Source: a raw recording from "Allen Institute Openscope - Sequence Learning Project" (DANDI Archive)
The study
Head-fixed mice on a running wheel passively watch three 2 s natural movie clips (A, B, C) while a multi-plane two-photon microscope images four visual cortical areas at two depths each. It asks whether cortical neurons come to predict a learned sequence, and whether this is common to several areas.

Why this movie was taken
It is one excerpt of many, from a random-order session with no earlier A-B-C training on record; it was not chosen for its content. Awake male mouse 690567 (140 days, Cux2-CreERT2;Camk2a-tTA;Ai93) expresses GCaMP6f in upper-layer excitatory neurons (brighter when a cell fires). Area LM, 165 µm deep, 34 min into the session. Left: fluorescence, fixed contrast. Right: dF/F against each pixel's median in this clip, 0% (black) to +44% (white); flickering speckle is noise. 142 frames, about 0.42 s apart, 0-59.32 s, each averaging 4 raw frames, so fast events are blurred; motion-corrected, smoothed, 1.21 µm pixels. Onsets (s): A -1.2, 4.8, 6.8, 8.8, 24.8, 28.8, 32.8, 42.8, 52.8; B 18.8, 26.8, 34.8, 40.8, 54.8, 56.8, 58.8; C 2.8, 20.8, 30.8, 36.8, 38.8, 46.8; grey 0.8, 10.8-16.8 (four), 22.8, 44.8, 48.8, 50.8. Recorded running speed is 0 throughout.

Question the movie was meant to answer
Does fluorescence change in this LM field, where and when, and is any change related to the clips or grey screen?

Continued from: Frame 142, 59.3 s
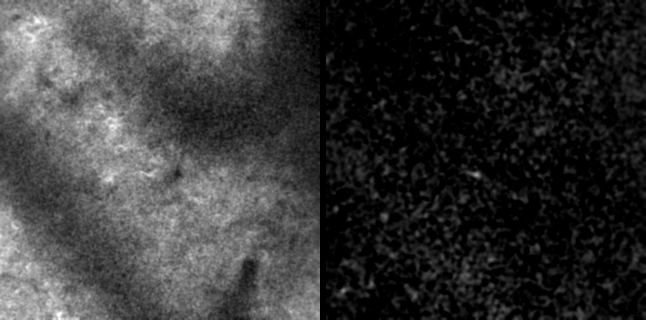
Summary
This field samples upper-layer pyramidal neurons in LM. Spikes admit calcium, which brightens GCaMP6f in somata and in the surrounding mesh of dendrites and axons. Activity was sparse and rapidly changing: at most moments only a few cells were active, often for just one or two 0.4 s frames, while a stationary mouse watched. At 0.0 s, 1.2 s into A, almost nothing was active. Small groups fired during C (2.9-3.8 s), A (5.5-6.7 s) and B (20.2-20.6 s), but also through the long grey period (13.0-18.9 s) and on grey at 46.3 and 50.5 s, so a clip was not required. Nevertheless some neurons returned to the same moment of a clip on several showings, so visual drive and ongoing recurrent activity combine here. Local neuropil rises at 8.4-8.8 s and 50.5 s look like real tissue activity. The much more obvious field-wide rise and collapse in each B, and the falls in A and C, are most likely stray light from the screen.

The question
Yes, in part. Fluorescence clearly changes in scattered somata (35.8, 48.0 s), and some of this is clip-related. After removing the common background, many more of 160 active spots repeated at one phase of a clip than when clip labels were shuffled: 24 for A, 18 for B and 17 for C at p < 0.01, against about 1.6 expected for each. Not every spot need be a separate cell. The clearest cells are early A (5.5, 25.2, 43.3, 53.4 s), mid A (10.1, 34.1, 44.2 s), late A (0.4, 6.7, 10.5, 26.5, 44.6 s), mid B (35.3-35.8 and 55.5 s; another at 28.2, 35.8, 56.0 s), late B (20.6, 28.6, 36.6, 58.5 s), early C (3.4, 39.5, 47.5 s) and the end of C (4.6, 38.7, 40.8, 48.8 s). None fired on every showing. The whole-field signal is also firmly clip-locked, raised 0.6-1.3 s into B and collapsing 1.4-2.0 s in, but it should not be read as a neural response. No consistent grey-onset response emerged. Learned prediction is not tested.

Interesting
First, the field-wide signal in B and C changes by nearly the same absolute amount in vessel shadows as in tissue twice as bright, whereas its fluctuations on constant grey grow with brightness. An AM plane from the same mouse and session shows the same clip time course (r = 0.95) at similar absolute size, although it is half as bright. Resting structure neither blurs nor moves. Screen light reaching the detector fits all of this; I am fairly sure, though a smaller neuropil response could hide beneath it. Replaying the clips with the laser off, and the luminance trace of each clip, would settle it.

Second, clip A appears to pass through an early, a middle and a late set of cells, each skipping some showings: the late-A cell fired in five of nine As. This resembles the brief, well-timed but variable-strength episodes described for natural movies in V1 (PMC8397750). I am fairly confident of the locking and less so of what feature drives it. Segmented traces over the whole session would measure reliability.

Third, a lower-central soma burst repeatedly at 13.9, 14.7-16.4, 18.1-18.9 and 20.2-20.6 s, spanning grey and B, while a different soma only 14 µm away fired 0.5-1.0 s into B at 35.3-35.8 and 55.5 s. Near neighbours may thus follow internal state and the movie separately. My confidence in the separation is high and in the state link low. Pupil and facial-movement records could test it.

